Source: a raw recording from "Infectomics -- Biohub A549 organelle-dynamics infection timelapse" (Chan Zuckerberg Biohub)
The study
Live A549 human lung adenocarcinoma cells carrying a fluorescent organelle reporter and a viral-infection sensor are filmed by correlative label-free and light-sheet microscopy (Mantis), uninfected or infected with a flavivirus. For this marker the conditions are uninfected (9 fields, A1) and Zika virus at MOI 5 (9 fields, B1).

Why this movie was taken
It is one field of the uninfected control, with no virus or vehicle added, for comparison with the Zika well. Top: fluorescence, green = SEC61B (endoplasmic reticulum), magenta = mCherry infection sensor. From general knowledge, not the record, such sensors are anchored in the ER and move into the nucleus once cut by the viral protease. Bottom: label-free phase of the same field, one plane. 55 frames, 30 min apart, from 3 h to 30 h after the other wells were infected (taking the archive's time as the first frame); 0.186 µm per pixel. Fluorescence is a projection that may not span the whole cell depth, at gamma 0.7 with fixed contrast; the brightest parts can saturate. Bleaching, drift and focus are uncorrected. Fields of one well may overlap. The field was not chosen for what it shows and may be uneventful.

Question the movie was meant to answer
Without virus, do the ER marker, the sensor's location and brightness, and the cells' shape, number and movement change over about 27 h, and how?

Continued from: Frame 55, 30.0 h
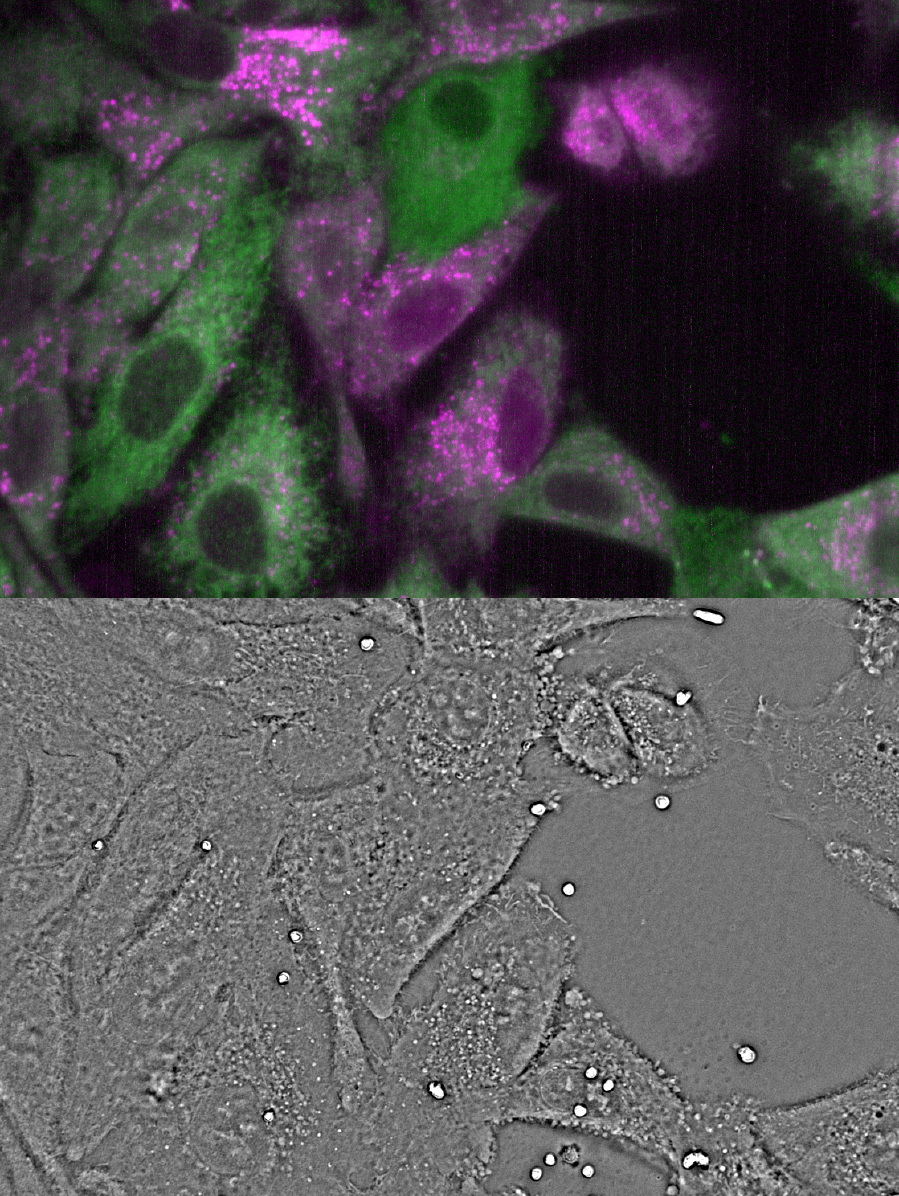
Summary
A549 cells maintain a loose sheet by balancing actomyosin contraction, adhesion and lamellar protrusion, with the ER filling the thicker cytoplasm and wrapping each nucleus. From 3 to 7 h, cells remodelled contacts at the free edge, and by 11.0 h a dim SEC61B cell had closed a small pocket. Nuclei bent, pinched and recovered, while sensor puncta, probably lysosomal or Golgi-linked, repeatedly regrouped around them.

Six cells divided: the brightest SEC61B cell (8.0–9.0 h), a left-edge cell with one daughter in view (13.0–14.0 h), the rounded-nucleus cell and the top sensor cell (both 16.0–17.0 h), a top-edge cell (22.5–23.0 h) and the isolated cell (29.0–30.0 h). Daughters rebuilt ER-lined nuclei and respread. Late in the film, the large top cell abruptly lost its extension (by 28.0 h), and a SEC61B-rich cell, probably the same one, entered space vacated by the isolated cell. Some apparent sheet advance was shared drift.

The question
The movie answers this partly. SEC61B kept its reticular, perinuclear distribution, but its signal roughly halved across the field by about 15 h and partly recovered after 25 h. A second field of this well followed the same course, so it isn't peculiar to one lineage. Bleaching, expression and changing depth could all contribute.

The sensor stayed mainly cytoplasmic. Haze in the two central nuclei changed little from 3 to 23.5 h; it looks stronger because overlying SEC61B fell several-fold. Total sensor signal dipped near 15 h, then rose after about 25 h. The left-hand central nucleus rose too, alongside overlying ER, so depth or spreading cytoplasm may explain it. In a Zika field of the same experiment, many nuclei instead became brighter than their cytoplasm by about 20 h.

Shape and position changed continually. Six divisions show proliferation, but cells crossing the field edge prevent a reliable net count. I saw no clear death.

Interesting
1. Sensor-rich cells carry diffuse nuclear sensor without virus, from the first frames. Leaky cleavage or a free mCherry fragment could explain it, as could out-of-focus cytoplasm; mCherry has also been seen in nuclei of uninfected HeLa control cells [PMC13399571]. A related study divided nuclear reporter by ER signal to correct for out-of-focus light [PMC9640912]; here that ratio would rise falsely as SEC61B fades. I am fairly sure of the haze, not its origin. Confocal sections, immunoblots and a cleavage-resistant sensor would separate these, and would help set a threshold for the Zika wells.

2. One post-mitotic nucleus went from apparently two compartments (11.0 h) to a horseshoe (12.5 h), rounded, then creased again (18.0–19.0 h). This could reflect uneven envelope reassembly or later cytoskeletal compression. I am fairly sure of the shape changes, less of the cause. Lamin and DNA markers, with and without actomyosin inhibition, would test it.

3. Nuclei and puncta changed places within hours in the right-hand central cell (12.5–14.5 h and 25.0–28.0 h). Nuclear displacement and motor transport may be coupled. I am confident of the rearrangement, unsure of the puncta's identity. Lysosome and Golgi markers plus acute dynein inhibition or microtubule disruption would test this.

